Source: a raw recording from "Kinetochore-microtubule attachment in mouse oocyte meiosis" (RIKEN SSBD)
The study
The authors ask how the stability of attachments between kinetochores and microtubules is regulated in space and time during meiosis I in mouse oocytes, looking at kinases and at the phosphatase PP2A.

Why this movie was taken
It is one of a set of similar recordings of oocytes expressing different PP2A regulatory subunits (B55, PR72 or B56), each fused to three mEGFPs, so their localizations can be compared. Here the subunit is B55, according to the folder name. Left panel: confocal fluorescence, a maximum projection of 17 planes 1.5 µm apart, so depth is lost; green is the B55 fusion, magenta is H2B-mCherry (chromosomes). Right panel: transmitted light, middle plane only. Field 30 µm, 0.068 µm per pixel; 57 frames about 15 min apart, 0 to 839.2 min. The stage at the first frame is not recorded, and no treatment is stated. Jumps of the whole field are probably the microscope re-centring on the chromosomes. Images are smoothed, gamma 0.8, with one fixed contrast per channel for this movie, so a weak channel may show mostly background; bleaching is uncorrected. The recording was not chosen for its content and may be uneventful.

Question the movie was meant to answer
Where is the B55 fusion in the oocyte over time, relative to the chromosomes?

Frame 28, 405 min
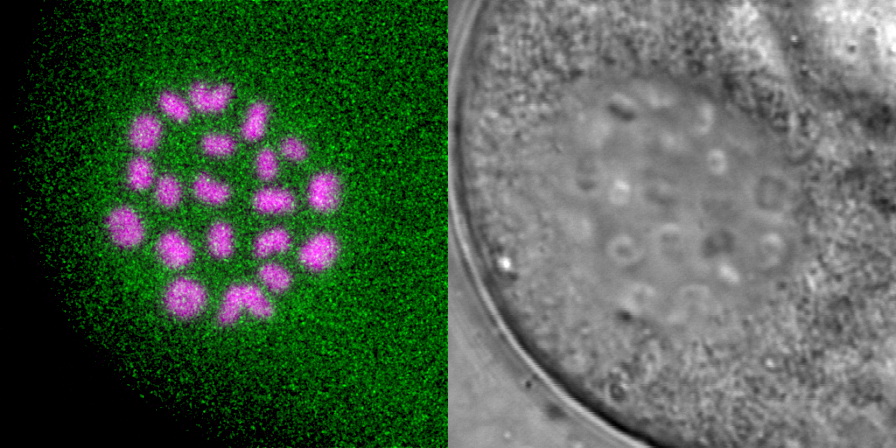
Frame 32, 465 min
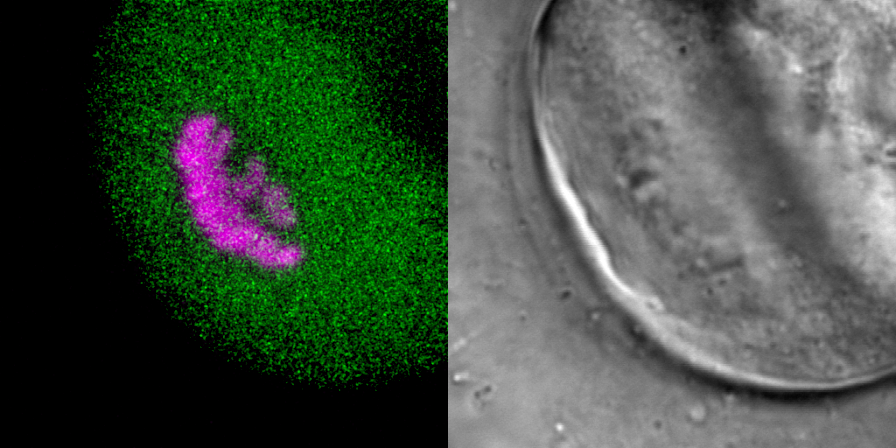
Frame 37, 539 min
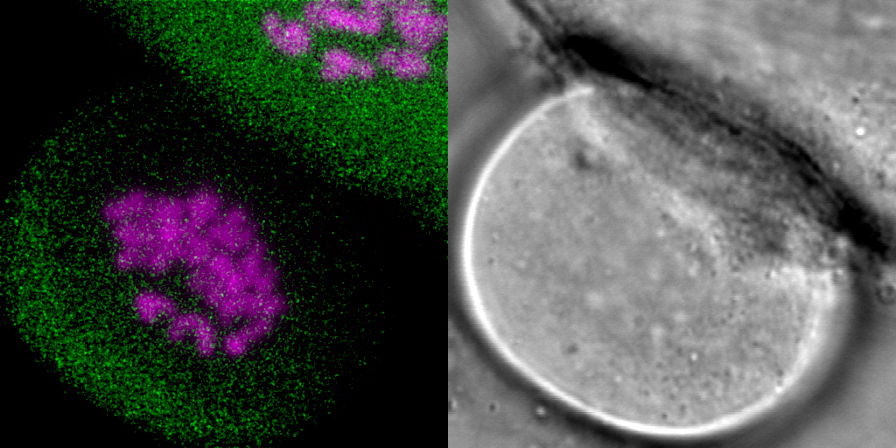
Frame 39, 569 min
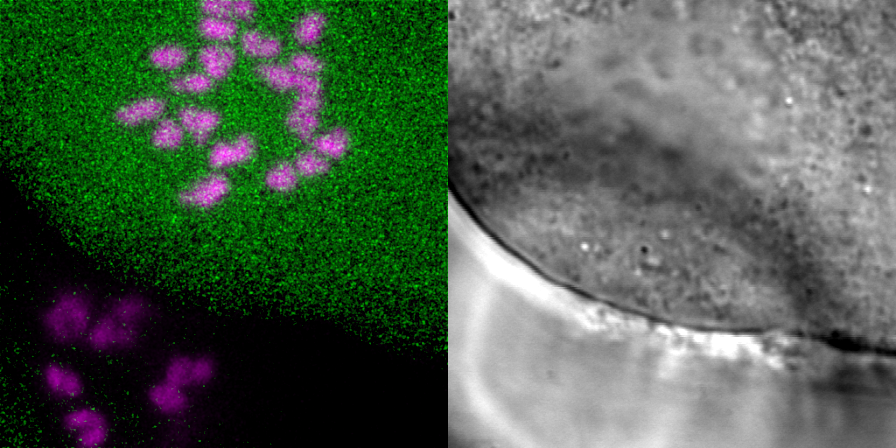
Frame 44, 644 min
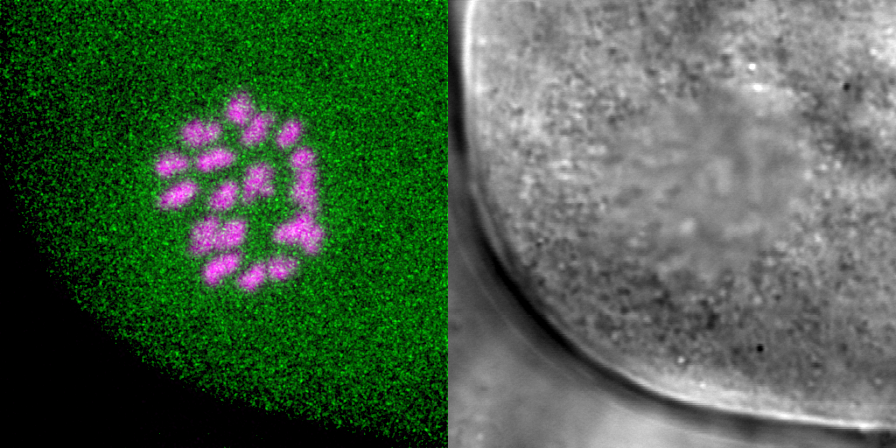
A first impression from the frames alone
The polar body loses its B55 signal while its chromosomes keep H2B and stay condensed. In the frames, the polar body still has clear B55 signal around its chromosomes at 524 min. By 539 min the signal is very low over the chromosomes and on the side facing the oocyte, with a weak arc left on the far side, and by 569 min it is near background. H2B-mCherry remains obvious and the adjacent oocyte keeps its B55. Inference: soluble protein leaked out or was degraded in a failing polar body while chromatin-bound histone stayed. The retained far-side arc and the re-centred stack mean that shading or depth could contribute, and uniform leakage alone would not predict an arc.

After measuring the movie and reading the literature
Polar body dims in green; cause unresolved, probably optical
In one movie, the small cell cast off by a mouse egg appears to lose its green-tagged protein within half an hour, but the view was shifting and the display hides weak green signal, so the fading is more likely an imaging effect than proof that the protein left, although a partial real loss cannot be ruled out.

Two things must be said first. The tests that would settle the cause, namely the raw z-stack, an inert GFP and a membrane dye, cannot be run here. And one test I could run came out against a simple shadow: from frame 36 to 37 green falls more on the oocyte-facing chromosomes than on the far ones (near/far ratio 0.74 to 0.40) while H2B does not (1.22 to 1.18).

The dimming itself is real on screen, in 1 polar body of 1 movie. After the first division the field follows the polar body, then shifts to the oocyte. Over frames 36-39 green over the polar-body chromosomes falls from 35 to about 1. H2B falls less and the oocyte stays bright.

Loss of protein is not established. Dimming begins next to the oocyte and sweeps outward; at frame 37 the far rim is still 48 while the near side is 4-8. A diffusible protein should even out in about a minute (inference), so slow leakage or breakdown should not leave that pattern unless the frame caught a very recent event. In the same frames the field jumps, the transmitted-light rim changes contrast and blurs, and the upper polar-body chromosomes dim and blur. H2B loses about 40%.

'Near background' is exaggerated. Green black is set above true dark, and a clipping-aware estimate leaves at least about 0.35-0.5 of the frame-36 green at frame 38, depending on assumed noise, against 0.62 of H2B. Maximum projection, smoothing, clipping and re-centring could together have produced much of the effect.

In sibling B55 oocyte L11, one metaphase plate shows green 18.8 against 1.7 and H2B 158 against 102 in different places beside a dark body. So green can nearly vanish from display while H2B stays obvious, without cell death, although excluded cytoplasm may contribute. In the same sibling, the only B55 movie where the polar body could be followed, it keeps its green (0 of 1 repeats). The B56 polar body was dim from the start without an abrupt loss.

I put optics plus display at about 55%, real leakage at 20% and a mixture at 18%. Bleaching and degradation are unlikely. Some far chromosomes stay sharp at frame 39, so departure from the imaged depth is not sufficient alone. The polar-body chromosomes also separate between frames 36 and 38, which does not show death.

The source paper was not readable; its record does not mention this. The nearest paper opened, PMC5432312, reports diffuse B55alpha in the oocyte, without a polar-body time course in the passages read. A real loss would be ordinary polar-body degeneration, already expected.

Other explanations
1. Membrane rupture or permeabilisation with leakage (about 20%). For: abrupt fall, chromatin-bound H2B kept, no H2B sweep. Against: far rim bright at frame 37, outline intact, estimated residual above medium. A frame caught during a very recent or barrier-limited leak would escape the gradient argument.
2. Mixture of optics and a modest real loss (about 18%). Compatible with every measurement; not separable here.
3. B55 degradation in the PB (about 4%). Against: one-sided gradient; not seen in L11.
4. Bleaching of the small PB pool (about 3%). Against: abrupt and one-sided; oocyte green in the same field does not fall.
Pure exit from the stack is counted inside the best explanation: supported by blur, opposed by sharp far chromosomes.

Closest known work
Nearest opened: PMC5432312 (passages): PP2A-B55alpha in mouse oocytes is nuclear at GV and spread through the oocyte after GVBD. Same: diffuse B55. Differs: fixed immunofluorescence, no polar-body time course in the passages read.
PMC3179692 (opened, passages): calls polar bodies destined for apoptosis/degeneration; no loss of soluble fluorescence in the passages read.
PMC7363986 (opened, passages): used only to identify the source.
PMC9337984 (title and opening only): second polar body in the zygote; not a test.
Left as new: only one unexplained, one-sided green dimming in one polar body. Searches 15, 25-27, 30, 31 found no description of it.

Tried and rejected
Green/H2B ratio over time: misleading because green is clipped. Variance-versus-mean estimate of black level: saturates, no usable intercept. Diffuse mCherry as a second soluble marker: 0.5-1.5 units, mixed with chromosome halo. Pure defocus: far chromosomes sharp. Near/far H2B as a test for shadow: came out against it. Pooled zero level: contaminated by unclipped pixels. L3 edge strip: not interpretable.

